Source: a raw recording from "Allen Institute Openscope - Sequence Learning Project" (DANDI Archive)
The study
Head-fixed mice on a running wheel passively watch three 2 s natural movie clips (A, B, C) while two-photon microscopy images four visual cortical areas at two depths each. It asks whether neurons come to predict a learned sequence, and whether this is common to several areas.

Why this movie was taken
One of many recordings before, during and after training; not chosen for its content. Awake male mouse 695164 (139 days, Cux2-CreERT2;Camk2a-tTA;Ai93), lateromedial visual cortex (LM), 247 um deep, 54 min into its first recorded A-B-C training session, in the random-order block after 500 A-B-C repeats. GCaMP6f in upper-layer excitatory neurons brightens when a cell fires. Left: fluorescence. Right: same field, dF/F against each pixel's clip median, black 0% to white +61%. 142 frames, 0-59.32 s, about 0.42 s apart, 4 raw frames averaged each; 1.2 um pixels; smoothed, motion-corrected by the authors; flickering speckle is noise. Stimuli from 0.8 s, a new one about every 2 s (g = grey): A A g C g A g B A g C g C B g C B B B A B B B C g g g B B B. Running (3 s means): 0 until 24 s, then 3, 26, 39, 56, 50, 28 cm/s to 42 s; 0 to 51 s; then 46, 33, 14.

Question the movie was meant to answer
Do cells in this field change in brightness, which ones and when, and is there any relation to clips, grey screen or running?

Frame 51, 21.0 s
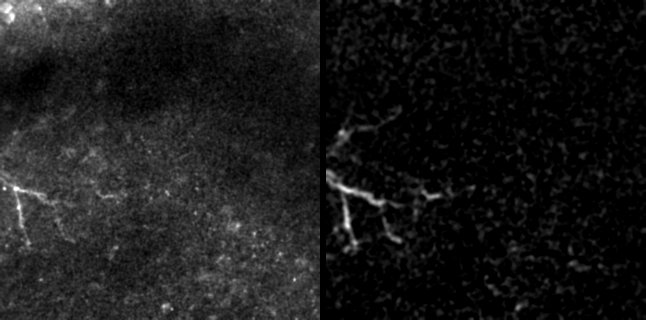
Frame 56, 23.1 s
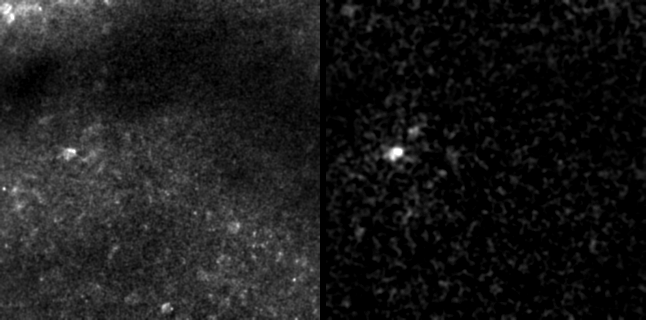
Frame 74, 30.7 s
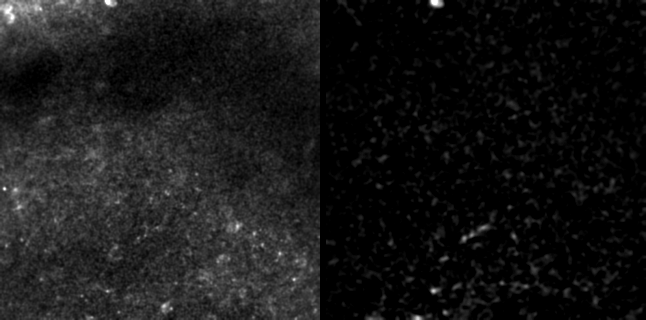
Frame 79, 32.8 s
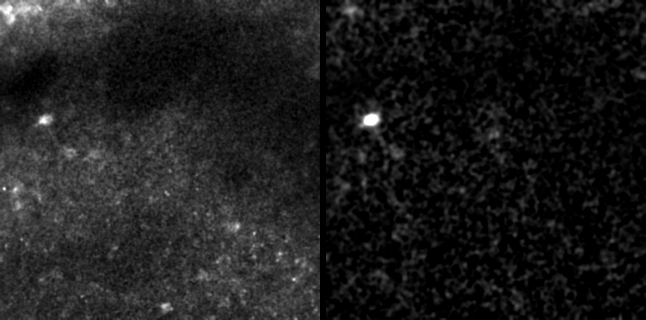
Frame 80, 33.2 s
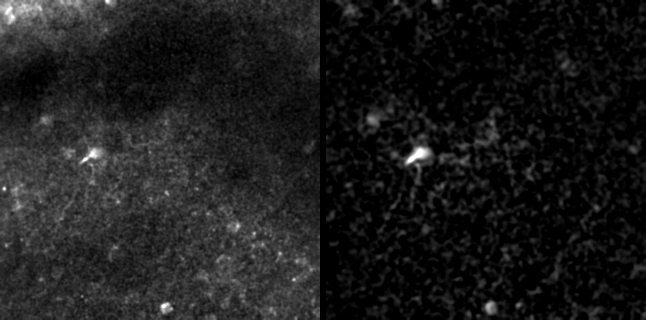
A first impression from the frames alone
An edge neuron missed by the notes seems to mark B onset on at least six repeats, including consecutive Bs. The notes report this cell once (15.1 s, 0.2 s into B). In the sheets a soma-sized rise sits at the same border position at 15.1 (strong), 26.9, 37.0, 55.1, 57.2 and 59.3 s. Each falls about 0-0.4 s from a B onset. The preceding stimulus was grey, C or B, and the mouse was still at 15.1 s and running at most later ones. I do not see it clearly at the B onsets near 41.2 or 45.4 s, so it skips trials. The timing is tighter than for the elongated early-B neuron, and it also fires on repeated Bs. This suggests a content-driven onset response that is neither strongly adapted nor gated by running. The rises at 26.9 and 37.0 s come so close to onset that frame timing, the tail of the previous clip or anticipation must be checked. Only selected frames are shown, so off-B activity is not excluded.

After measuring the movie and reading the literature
Edge neuron often fires when clip B starts
One neuron cut by the edge of the picture was bright just after clip B began on 6 of 11 showings (one of these already under way before the start) and after 0 of 19 starts of other clips or grey, which fits ordinary selective but unreliable tuning to a moment of a movie.

Tests that could not be run come first: this cell over the whole session at 9.5 Hz, its behaviour in the A-B-C block, and eye or pupil records. What follows is one neuron, one minute and eleven B trials.

A soma cut by the right edge of this lateromedial field is bright just after clip B starts. All six times named by the first reader show a rise in one place. After subtracting neuropil, 6 of 11 B onsets exceed 4 robust SD and 0 of 19 A, C or grey onsets exceed 3. One of the six, at 59.3 s, continues a bout that began at 58.5 s, before that onset, so 5 of 11 are clean. Three Bs give about 2 SD and two give nothing. Of seven bouts above 3.5 SD, five start at B onset; the others start in grey at 0.4 s and late in B. The B preference has p about 3.6e-5, or 0.009 to 0.027 after correction, depending on how many regions are counted.

Processing is an unlikely source. Image shifts are small and uncorrelated with the trace, no other border site of 102 shows it, and it persists without neuropil subtraction. The dF/F panel's median baseline cannot be the cause, because the left panel shows it too. Averaging four raw frames blurs timing to 0.42 s, so onset lag is uncertain by about one bin. It cannot make the cell prefer B. A one-minute excerpt, however, could overstate selectivity. Part of the 26.9 s frame is a neighbouring transient, but dropping that trial leaves p=0.002.

The added claims shrink. Repeated Bs respond on 3 of 6 trials (2 clean) against 3 of 5 first Bs, so strong adaptation is not seen but a weaker one is not excluded. Running is not required, on the strength of one response in three still trials; 5 of 8 running trials respond. That image content drives the cell is inferred, not tested.

Such tuning is ordinary here: the field has early-A and early-C sites, and 3 of 3 other movies have early-C sites. I could not identify this neuron in the same mouse's other two movies. The nearest paper I opened, PMC8397750, describes brief, well-timed but stochastic movie episodes in V1; this adds one example in LM. No source paper was found.

The only A-to-B transition, the learned order, gave no response. The next two Bs also failed, so a slow fall in gain is likelier than suppression of an expected clip. Aligning this cell to all A-B and other B onsets would decide.

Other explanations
1. Anticipation or timing error (<5%): mean is flat before onset, but the frame-time convention is undocumented and bins are 0.42 s, so a shift of one bin cannot be excluded. If times mark the start of each block, as t=0 suggests, 26.93 and 37.02 s lie after onset. The 58.48 s bout did begin before an onset, in late B.
2. Border motion or different cells (about 2%): shifts tiny and uncorrelated, position fixed, 0 of 102 control border sites.
3. Neuropil or a passing neurite: partial at 26.9 s only; early-B neuropil is 0.5 SD against A 1.6.
4. Generic onset or arousal: A, C and grey onsets flat. An eye or arousal change evoked by B itself is not excluded (about 5-10%).
5. Chance selection (about 5%): corrected p 0.009 to 0.027 depending on the ROI list; trials are clustered in runs.
6. Shared early-B drive: trial correlation 0.38 with ROI (122,165), -0.10 with the elongated early-B neuron; at most modest.

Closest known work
Nearest: PMC8397750 (opened), Xia et al. 2021: mouse V1 neurons answer repeated natural movies in sparse, temporally precise but stochastic episodes, median 0.66 s, with variable rate. Same: brief fixed-time episode, variable amplitude. Differs: V1, one repeated movie, no interleaved clips or trained sequence. What is left as new: only one more example, in LM, in randomly ordered clips.
PMC10849505 (opened): L2/3 V1, trained grating sequence; element-selective cells, more peaks near onset after training, no substitution prediction error. Differs: gratings, V1.
PMC8967903 (opened): running modulation across visual areas; not onset tuning.
PMC7018721 (abstract only): few highly responsive V1 neurons represent natural images; static images.

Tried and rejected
Border motion, repeated frames, border artefact and neuropil rejected as the main cause. Matching to the mouse's other two sessions: vessels align (r 0.92-0.95), fine patch match only 0.42-0.45; signal at the predicted positions is not B-selective, counted neither for nor against. Checks failed on a function argument; a check stopped before the last movie, completed in a check. Not runnable here: full-session 9.5 Hz alignment, sequence-block responses, eye data.

